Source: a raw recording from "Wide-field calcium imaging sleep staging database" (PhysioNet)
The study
A collection of widefield GCaMP recordings from 12 mice at 16.81 Hz, divided into 10 s epochs that the authors scored as wake, NREM sleep, REM sleep or artefact; the title indicates it was made for sleep staging.

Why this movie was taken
It is one minute of one recording of many, from mouse Ms9, picked to hold a change of state if there was one, not for what it shows. The authors' scores are: 0-10 s awake, 10-30 s NREM, 30-50 s awake, 50-60 s NREM. No stimulus is mentioned. The single view is the whole dorsal cortex, front apparently up. Grey level is the processed calcium signal: mid-grey baseline, white +3.3%, black -3.3%; outside the brain is black. One contrast is used throughout. The 504 frames cover 0-60 s (about 0.12 s each), each the mean of 2, enlarged 4-fold. Single cells are not resolved. The whole-brain mean appears to have been removed, so shared slow waves are hidden and regions can look opposed. Spatial scale and mouse line are not given.

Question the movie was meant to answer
Do the spatial pattern, size or timing of cortical calcium fluctuations differ between epochs scored as awake and as NREM sleep, and if so, where?

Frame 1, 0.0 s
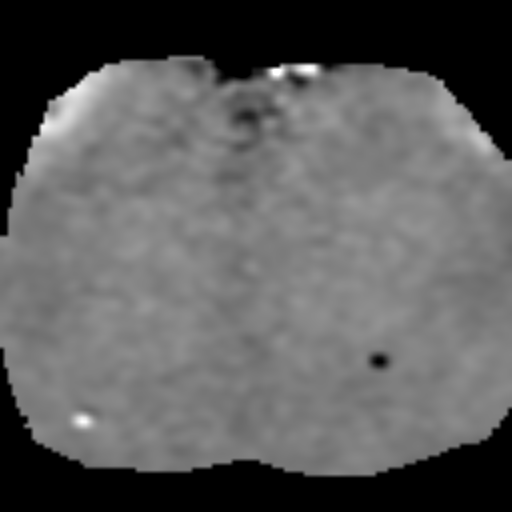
The mouse's dorsal cortex is filmed whole: both hemispheres, with frontal and motor areas toward the front, somatosensory cortex in the middle and to the sides, retrosplenial cortex along the midline and visual cortex behind. GCaMP brightens when spiking and synaptic input raise calcium, so each point pools many cell bodies and much neuropil. From other work, callosal and thalamic connections make matching areas of the two hemispheres rise and fall together. In wakefulness, brainstem and basal forebrain arousal systems keep cortical neurons depolarised, and activity follows movement and sensation area by area. In NREM sleep that drive falls, and neurons alternate between firing and silence in slow waves that often travel across cortex. The recording tests whether this shift shows in regional calcium, though removing the whole-brain mean hides whatever all areas share.

The mouse is scored awake, and most of its cortex sits near baseline, with no area clearly active or suppressed against the rest. Both anterolateral margins are raised, the left more strongly, which could be frontolateral activity or an edge effect. The low medial frontal patch lies where large midline veins run, so blood or motion may contribute. One frame cannot establish state.

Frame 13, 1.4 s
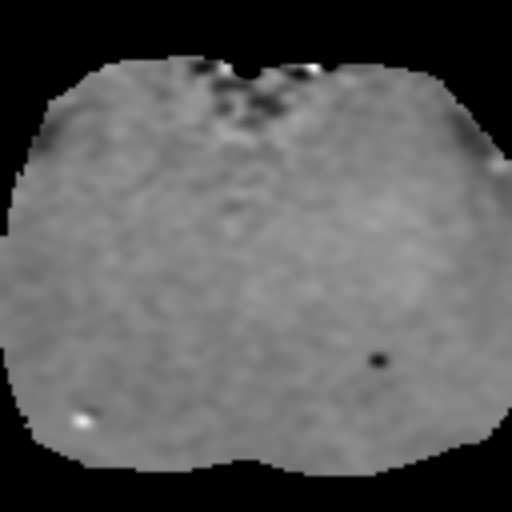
The awake cortex is mildly active in its central somatosensory areas within the first second, while frontal-motor, retrosplenial and visual cortex stay close to baseline. From about 0.2 s calcium there is 0.2-0.4% up on the right and 0.1-0.3% up on the left, rising and falling from moment to moment, and the right side is highest at the end, near 0.4%. Matching areas on the two sides probably share thalamic or callosal input. Quiet wakefulness with slight limb or trunk sensation would fit, but no behaviour is shown, and a rise shared by all areas would have been removed.

The two anterolateral margins change together. Their raised signal is almost gone within about 0.2 s, then both sink to about 0.8% below baseline and stay low. Matched frontolateral areas could fall silent together, but the band hugs the edge and the initial drop is quick for many GCaMP indicators, whose decay often takes several hundred milliseconds. Slight brain movement or blood-volume change is therefore at least as likely. The medial frontal patch reshuffles from moment to moment without spreading, which strengthens the case for vessels or motion there.

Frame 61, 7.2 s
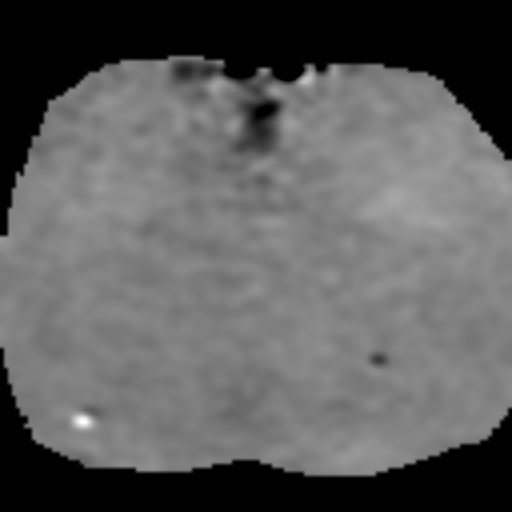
The awake cortex activates its central somatosensory areas on both sides, and later a smaller patch in right anterior somatosensory cortex. From about 1.5 to 3.9 s central calcium is raised in both hemispheres in pulses of a few tenths of a second, the largest at 2.5 s, near 0.8% on the right and 0.45% on the left. Right frontal-motor cortex joins at 3.2-3.6 s, near 0.4%. By 4.7 s the cortex has evened out. From 5.3 to 7.2 s the right anterior patch holds 0.3-0.5%, with a weaker left match. Callosal or thalamic input would recruit both sides together, and small limb, whisker or face movements could drive the central pulses and then the anterior patch, but no behaviour is shown. The central episode shows that wakefulness alone can bring clear regional fluctuations.

The anterolateral margins climb back over several seconds, the right sooner than the left. That slow recovery suits blood volume or a settling brain position, though a lasting lull in firing is possible. The midline strip is slightly low at 3.3 s, clearly high at 4.8-5.4 s and gone soon after; it follows the sagittal sinus, so blood or motion probably explains it better than retrosplenial firing. The medial frontal patch rises with it, which supports that reading.

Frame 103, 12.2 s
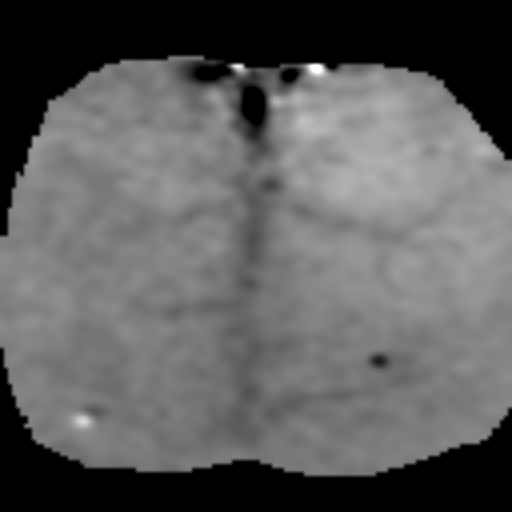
Soon after the 10 s boundary, in the epoch scored NREM, the right frontal and motor cortex becomes strongly active relative to the rest. Before that, still scored awake, the right anterior somatosensory patch holds about 0.5% until 7.8 s and then fades, and somatosensory cortex of both hemispheres is faintly up between 9.7 and 10.6 s, the right more. From about 10.9 s calcium climbs in right anterolateral and frontal-motor cortex, reaches about 0.75% at 11.3 s, dips, and reaches about 0.9% at 12.2 s, with a left match of 0.2-0.3%, while posterior medial cortex sits lower. Many frontal neurons probably fire together here, as in the frontally strong slow waves known from NREM sleep, but a brief arousal or movement could do the same. The two peaks suggest that the episode is built from successive bursts.

The midline sinus and its branching veins darken alongside, the sinus by about 0.7%. More blood would absorb light, but veins hold no GCaMP, so a cortex-wide calcium rise would also leave them low once the mean is subtracted. The posterior low may likewise be relative, not silence.

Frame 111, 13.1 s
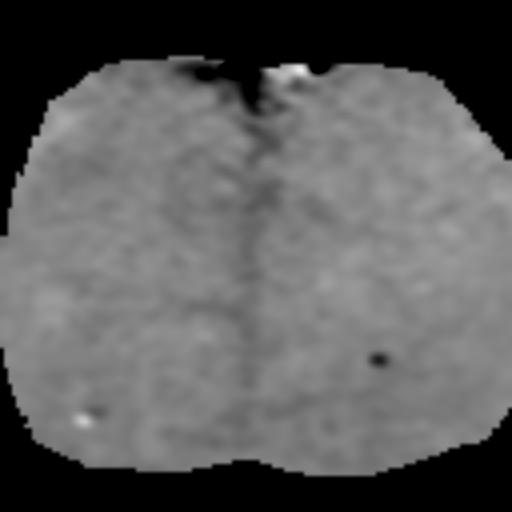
The right frontal-motor cortex comes down from its burst, and central somatosensory cortex of both hemispheres rises briefly as it does so. Frontal-motor calcium sags at 12.5 s, recovers to about 0.7-0.8% by 12.6-12.8 s and falls to about 0.2% by 13.1 s, while the faint left match flickers and then goes. At 13.0 s central somatosensory calcium is about 0.3% up on both sides. Activity may therefore pass from front to centre, as a slow wave or as motor and then somatosensory recruitment, though the central rise is small and could be partly relative to the subtracted mean. Because the episode has lasted about two seconds with several peaks, it is long for a single slow wave; several merged waves or a brief arousal fit better. The frontal neurons probably stop firing together within a few hundred milliseconds, and the indicator's own decay stretches the fall.

The branching veins lose contrast as the frontal cortex falls, though the sinus stays clearly low. Such a close match favours a widely shared calcium rise exposed by mean subtraction over blood volume, which lagged cortical calcium by about 0.6-1.5 s in other mice [PMC5648115], but does not exclude blood or motion. Posterior cortex evens out too, so its earlier low was probably relative.

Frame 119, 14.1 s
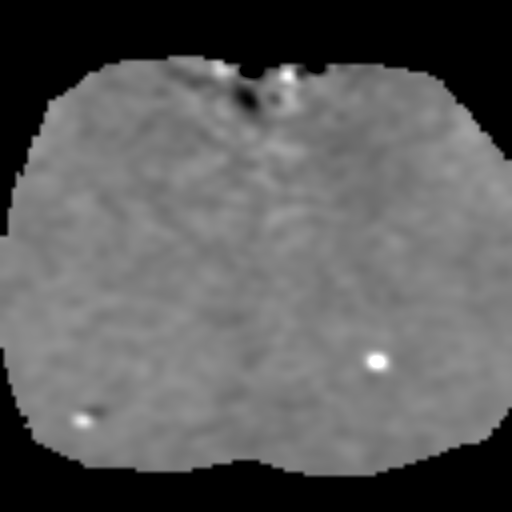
The right anterior cortex gives one more brief rise before the episode ends, then falls slightly below the rest of the cortex. Calcium is even at 13.4 s, jumps at 13.5 s to about 0.45% in right frontal-motor and anterolateral cortex, with a smaller rise in central somatosensory cortex on both sides, and declines through 13.7 s. By 14.1 s that frontal-motor area has dipped by about 0.25%, with only a faint left match. The neurons may be firing less together after the burst, as in the silent phase of a slow wave, but the dip is small and could be relative to the subtracted mean. The late pulse again suggests that this episode is a series of bursts rather than one.

The sagittal sinus loses its contrast unevenly and is nearly gone by 14.1 s. This fits the end of a shared calcium rise, though blood or motion could do the same. The small spot in right posterior cortex flips from very low to very high between 13.5 and 13.6 s without spreading, so it is probably an artefact, not local firing.

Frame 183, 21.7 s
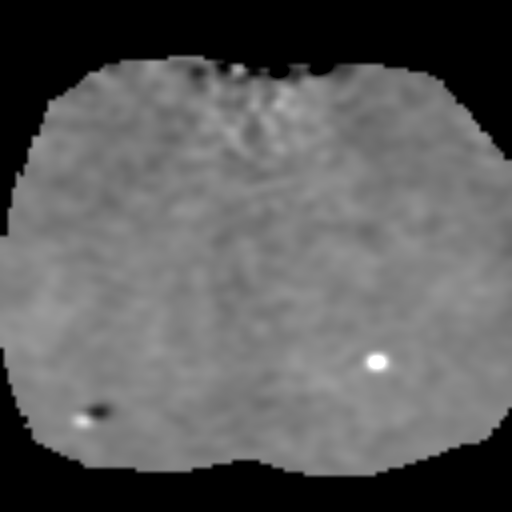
The cortex, scored NREM throughout this stretch, alternates quickly between its front and its centre, and this is the fastest sustained regional activity so far. Right anterolateral frontal-motor cortex rises in brief pulses of about 0.2-0.4 s, reaching 0.4-0.6%, at 14.3, 15.6, 18.5 and 18.9 s. Central somatosensory and parietal cortex rises in the gaps while frontal-motor cortex goes low, at 14.6, 15.2, 17.4 and 19.3 s and more lastingly at 20.1-20.5 s. The right centre reaches about 0.65% at 15.2 s, and the left joins in most central rises at about half the size. Slow waves of NREM could produce this: under anaesthesia, 0.4-4 Hz calcium waves run from front to back and leave anterior and posterior areas opposed [PMC5648115]. Here the centre follows the front by about 0.3 s at 14.3, 16.9 and 18.9 s, but the front follows the centre at 15.2-15.6 s, so one fixed direction of travel is not shown. Mean subtraction also deepens any such opposition, and small twitches remain possible.

The right posterior spot stays very high throughout, supporting an artefact, and the left posterior spot's growing dark neighbour suggests slight displacement of a fixed feature.

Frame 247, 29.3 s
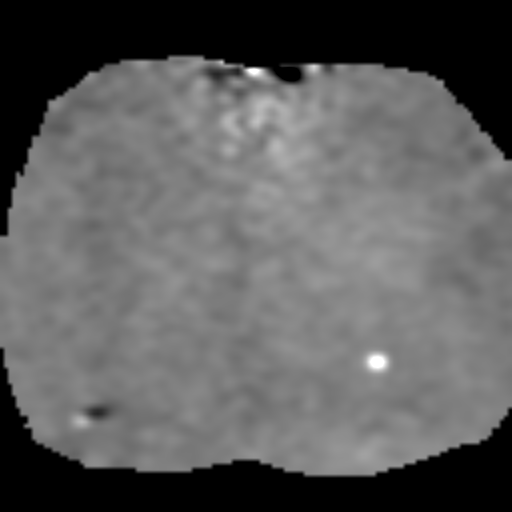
The frontal cortex falls relatively silent on both sides while the posterior cortex rises, and about a second later the pattern reverses, all in the epoch scored NREM. Right frontal-motor cortex first gives a brief rise of about 0.4% at 23.0-23.3 s, and both frontal sides dip at 24.5 s. Central somatosensory cortex then rises on both sides at 25.2-25.5 s, the right more, and from 25.8 to 26.5 s frontal-motor cortex is about 0.5% low in both hemispheres while parietal and visual cortex is 0.3-0.5% high. By 27.1-27.8 s the front is up again, with right sensorimotor cortex near 0.45% and the left 0.1-0.3%, and the posterior midline is low. A slow wave with frontal neurons in their silent phase and activity passing from centre to back would fit, and unlike most earlier events it is nearly equal on the two sides. Mean subtraction must exaggerate such an opposition.

Brain movement probably contributes: the anterolateral margins go from high to low and the hind edge brightens at 25.5-26.0 s, as a twitch or brief arousal would cause. The sinus is low at 25.9-26.0 s and again at 28.0 s, whichever end of the cortex is active. The right lead continues weakly to 29.3 s.

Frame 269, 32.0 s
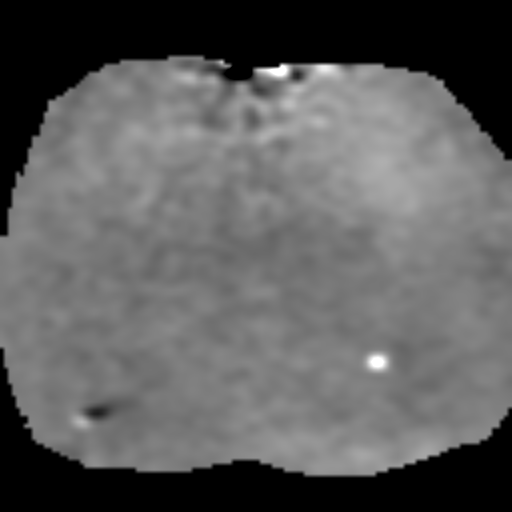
The right frontal-motor and anterolateral cortex switches from relatively quiet to strongly active, about two seconds into the epoch scored awake. From 30.2 to 31.3 s it sits 0.2-0.3% low, while right central somatosensory and parietal cortex is about 0.3% up until 30.5 s. The contrast has mostly evened out by 31.5 s. Within the next half second frontal-motor calcium climbs to about 0.7% on the right and 0.25% on the left, and central and parietal cortex on both sides drops to 0.1-0.3% below baseline. Neurons there probably begin firing together through shared thalamic or callosal input. Movement or whisking after waking could recruit them, but a leftover slow wave fits too, and the central low may only be relative to the subtracted mean.

No abrupt change marks 30 s, which is an epoch boundary and need not be the moment of waking. The rise is already close in size to the 12 s burst, yet it comes without clearly dark branching veins or a distinct low along the sinus, so a large shared calcium rise has less support here.

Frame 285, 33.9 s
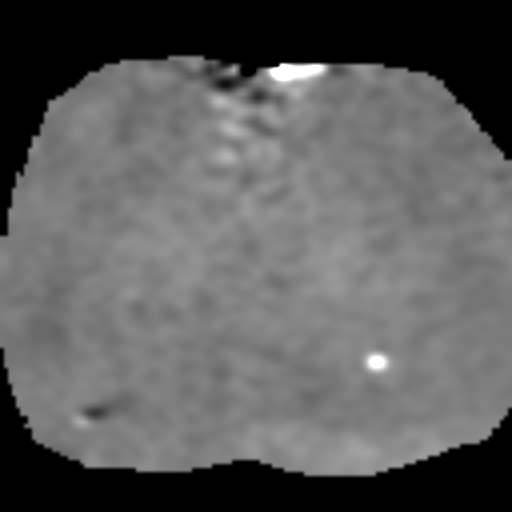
The right frontal-motor cortex strengthens to a peak as large as the burst near 12 s, within the epoch scored awake, and activity then passes to the centre. Calcium stays between 0.6 and 0.9% until 33.0 s, with its peak at 32.9 s and a left match of 0.2-0.3%, while central, parietal and visual cortex stays level or low. It wavers at 33.2 s and drops below 0.3% only after 33.5 s, so the whole rise has lasted about 1.8 s. From 33.7 s central somatosensory cortex is up on both sides, about 0.35% on the right and 0.2% on the left, and by 33.9 s right frontal-motor cortex is slightly low. A slow wave moving backward would fit, as would motor and then somatosensory recruitment during movement, and part of the shift could be relative to the subtracted mean.

Neither the size nor the length of this rise separates it from the one scored NREM. The sinus differs: it was strongly low at 12 s and here it is no lower than the cortex beside it. The two rises may therefore differ in how far calcium was shared across the cortex, or in blood or motion.

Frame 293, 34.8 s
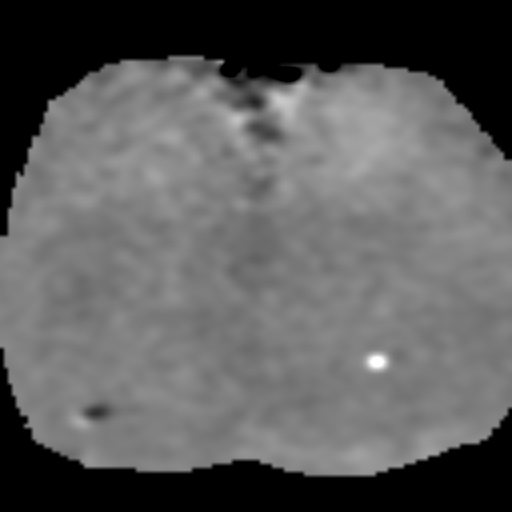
The frontal-motor cortex becomes active again within the epoch scored awake, about a second after its last rise ended, and again the right side leads. Calcium there goes from slightly low at 33.9 s to faintly raised by 34.4 s, then grows mostly in place to several tenths of a percent at 34.7-34.8 s, with a weaker, patchier left match. Neurons in this area probably raise their firing together over about half a second, through shared thalamic or callosal input. Repeated small movements could recruit them, but so could slow waves persisting into lighter sleep, and no behaviour is shown to decide.

As the front rises, the medial central cortex along the midline goes low, clearly from 34.5 s. This repeats the pairing seen at 32.0 s, so the front-centre contrast is a recurring pattern. The low zone is broad and diffuse, so it could be less medial firing, a relative effect of mean subtraction, or blood in the sinus. The same pattern appeared under NREM, so it does not separate the states.

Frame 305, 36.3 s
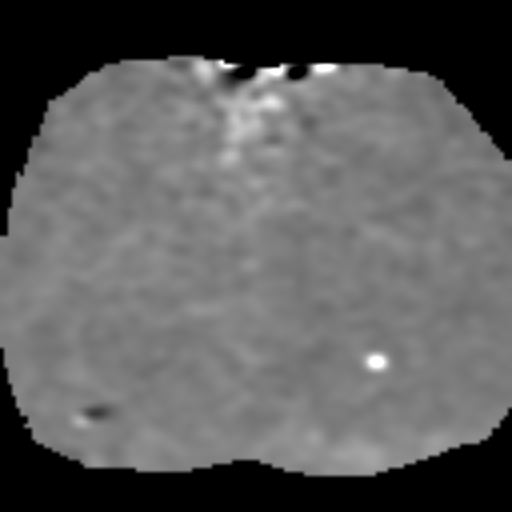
The right frontal-motor cortex raises its activity a little further, to about 0.7% at 35.1 s, then falls to about 0.35% by 35.6 s and to baseline by 35.8 s. This rise lasts just over a second, shorter than the one before it. It fades mostly in place, with the weak left match going first and no front moving backward, and by 36.0-36.2 s the right frontal-motor area has briefly dipped. Its neurons probably stop firing together within a few hundred milliseconds, with indicator decay smoothing the fall. A small movement ending or a slow wave passing into its silent phase would both fit.

The broad medial low narrows by 35.3 s to a strip along the sagittal sinus, so at least this later part is better explained by the vessel than by reduced medial firing. By 36.0-36.3 s the strip is gone, the medial frontal patch is high, and a thin branch, probably a vein, is faintly high in right somatosensory cortex. A shared calcium rise followed by a shared fall could produce this reversal after mean subtraction, since veins lack GCaMP; blood volume or motion remains possible.

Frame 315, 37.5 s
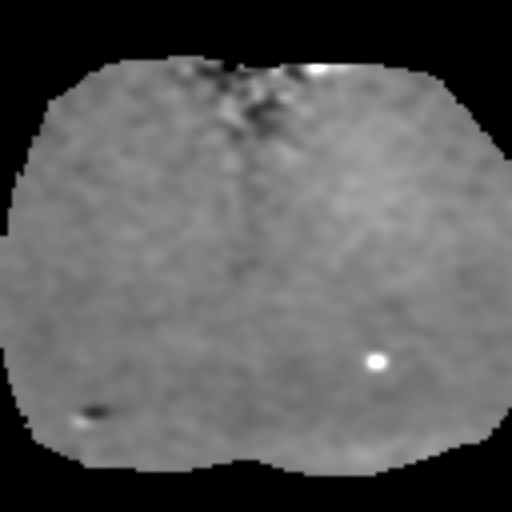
The frontal-motor and anterior somatosensory cortex becomes active a third time in this epoch scored awake. A faint rise on both sides begins at about 36.4 s. By 36.9-37.1 s right frontal-motor calcium is 0.5-0.6% up and the left 0.2-0.3%, while parietal and visual cortex on both sides is 0.2-0.3% lower. The early rise is nearly equal on the two sides, as expected if callosal or thalamic input recruits both. The right side sags to about 0.3% at 37.2 s and recovers by 37.5 s, when the left has gone and right anterior somatosensory cortex is strongest, near 0.75%. That may be two bursts, or one with a brief dip.

These rises began near 31.6, 34.4 and 36.4 s and peaked near 32.9, 35.1 and 37.1 s. Such spacing, a little over two seconds, could reflect slow waves persisting or repeated small movements, but three events do not establish a rhythm.

By 37.5 s the sagittal sinus and medial frontal patch are slightly low, after the patch was high at 36.8-37.0 s. The pairing suits a shared calcium rise revealed late by mean subtraction, or blood or motion.

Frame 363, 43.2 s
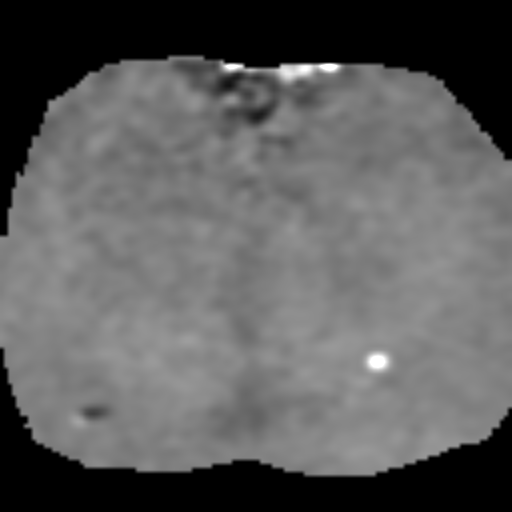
The right frontal-motor cortex gives two more strong rises within the epoch scored awake, and after the second its activity moves to the centre. The rise seen at 37.5 s wavers, then grows to about 0.65-0.8% near 38.8 s, with a left match of 0.1-0.25% and lower posterior cortex, and is gone by 39.4 s. Frontal-motor calcium is close to baseline until 40.3 s, then about 0.5% up from 40.6 to 41.5 s, again stronger on the right. By 42.0-42.2 s right central somatosensory and parietal cortex is 0.3-0.45% up, the left less, and by 43.2 s parietal cortex is up on both sides while frontal-motor cortex is about 0.2% low. A slow wave moving backward or successive recruitment during movement would fit, but about a second separates the frontal and parietal rises, long for a single wave crossing the cortex.

Frontal rises have now peaked near 32.9, 35.1, 37.1, 38.8 and 41 s, roughly 2 s apart. That spacing suggests a slow, loose repetition, perhaps of arousal fluctuations or small movements, and it is slower than typical NREM slow waves.

The sagittal sinus is low at 42.7-43.2 s. The broader posterior midline low could include quieter retrosplenial cortex, blood or mean subtraction.

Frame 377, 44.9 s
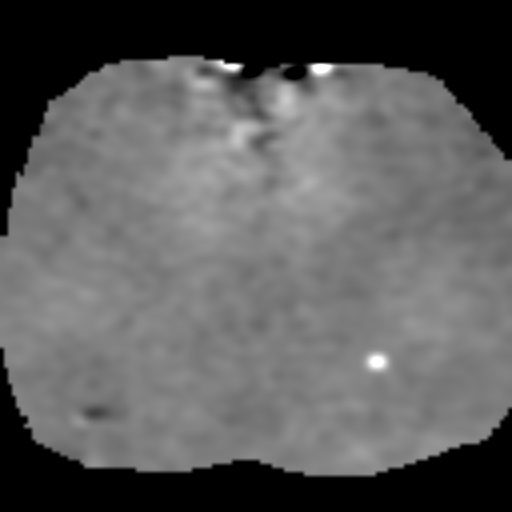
The medial frontal-motor cortex becomes briefly active on both sides of the midline, within the epoch scored awake. Before that, right central somatosensory cortex gives a short rise of about 0.5% at 43.6 s with little on the left. Medial frontal-motor cortex sits slightly below baseline until 44.0 s and shows a faint rise at 44.3 s, when the medial frontal patch is also high. From 44.6 s it grows to about 0.55% on each side at 44.9 s, while right anterolateral cortex goes 0.3% low. Neurons there, probably in secondary motor cortex, may be driven together by callosal or thalamic input. This rise is more medial and more even than the earlier right-led ones, so uneven expression or optics alone cannot explain where activity appears. A small movement or a slow wave could cause it. Spread from the unstable medial frontal patch may explain the faint 44.3 s rise, but the patch has returned to baseline by 44.9 s.

The posterior midline low fades, while a narrow strip along the sinus lasts until 44.0 s. At 44.9 s the sinus is not clearly low behind the active area, so a large shared calcium rise has little support here.

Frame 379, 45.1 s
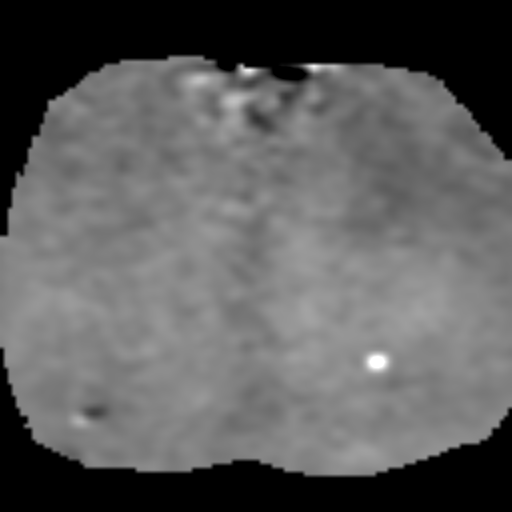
Activity in the awake-scored cortex shifts from medial frontal-motor cortex to central somatosensory and parietal cortex in about a quarter of a second. At 45.0 s the raised calcium extends backward on both sides of the midline, and right lateral somatosensory cortex is already faintly up. By 45.1 s the medial frontal rise has largely gone, central cortex is a few tenths of a percent higher in both hemispheres, and right anterolateral frontal-motor cortex is low, with only a weak left match.

The closely spaced views support a front-to-centre sequence better than the 42-43 s episode did. A slow wave travelling backward could produce it, as could motor then somatosensory recruitment during a small movement. Somatosensory cortex may instead be rising separately, since its early lateral rise is not continuous with the medial zone. The frontal loss is fast for indicator decay, so mean subtraction may exaggerate it as central cortex rises. The faint midline low again follows the sinus.

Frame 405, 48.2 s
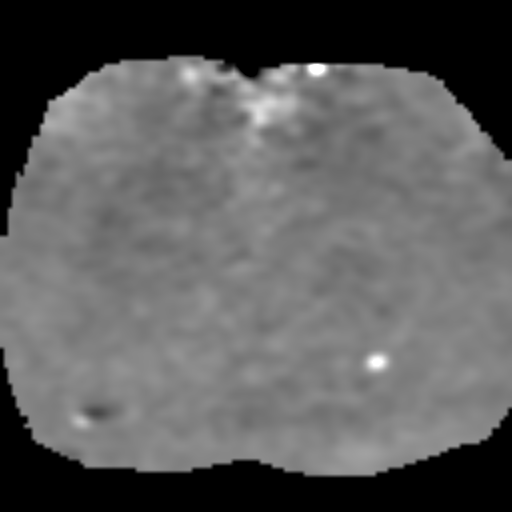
The awake-scored cortex quietens after the front-to-centre shift, then lateral somatosensory cortex becomes active on both sides. By 45.3-45.5 s central and parietal cortex is back near baseline. At 45.6 s right central-to-lateral somatosensory cortex rises again, to 0.25-0.35%, with a slightly weaker left match, and from 45.8 to 46.6 s the rise is confined to lateral cortex, about 0.3% on each side, while medial central cortex goes low. It fades by 47.0 s, with a weak return on both sides at 47.3 s. The gap of about 0.3 s makes this a new recruitment of whisker or face areas more likely than the same wave continuing sideways, though the low medial cortex could exaggerate the lateral rise after mean subtraction.

From 47.7 s the anterolateral margin brightens, clearly on the left and less on the right, while frontal-motor cortex sinks to about 0.3% low by 48.2 s, more on the right. The margin resembles the opening frame, so edge motion or blood is as likely as frontolateral firing. The medial frontal patch stays mostly high from 46.2 s, with a vein-like branch at 47.7 s. A shared calcium fall could leave vessels high after mean subtraction, though blood or motion remains possible.

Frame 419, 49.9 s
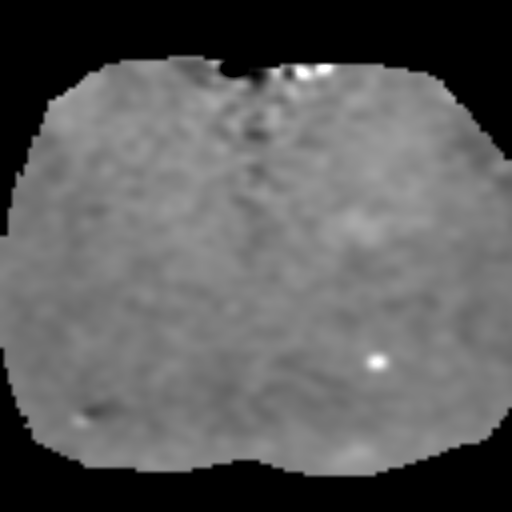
The right sensorimotor cortex goes from relatively quiet to active in the last two seconds of the awake-scored epoch. Right frontal-motor cortex is lowest at 48.4 s, about 0.5% down with a weaker left match, and has evened out by 48.8 s. At 49.0-49.2 s a faint rise appears in frontal-motor cortex and in a right anterior somatosensory patch, which then holds 0.3-0.45%. Frontal-motor calcium flickers and is up again at 49.9 s, about 0.35% on the right and 0.25% on the left, while posterior medial cortex is about 0.25% low. Neurons in the patch, perhaps a limb or face area, and in motor cortex are probably recruited together by thalamic or cortical input, as during a small movement. The order of the two areas is within the flicker, so the rise neither supports nor weakens a front-to-back wave.

By 49.9 s the medial frontal patch has lost most of its high signal and the anterior midline is slightly low. A shared calcium rise could again leave the vessels low after mean subtraction, but blood or motion also fits.

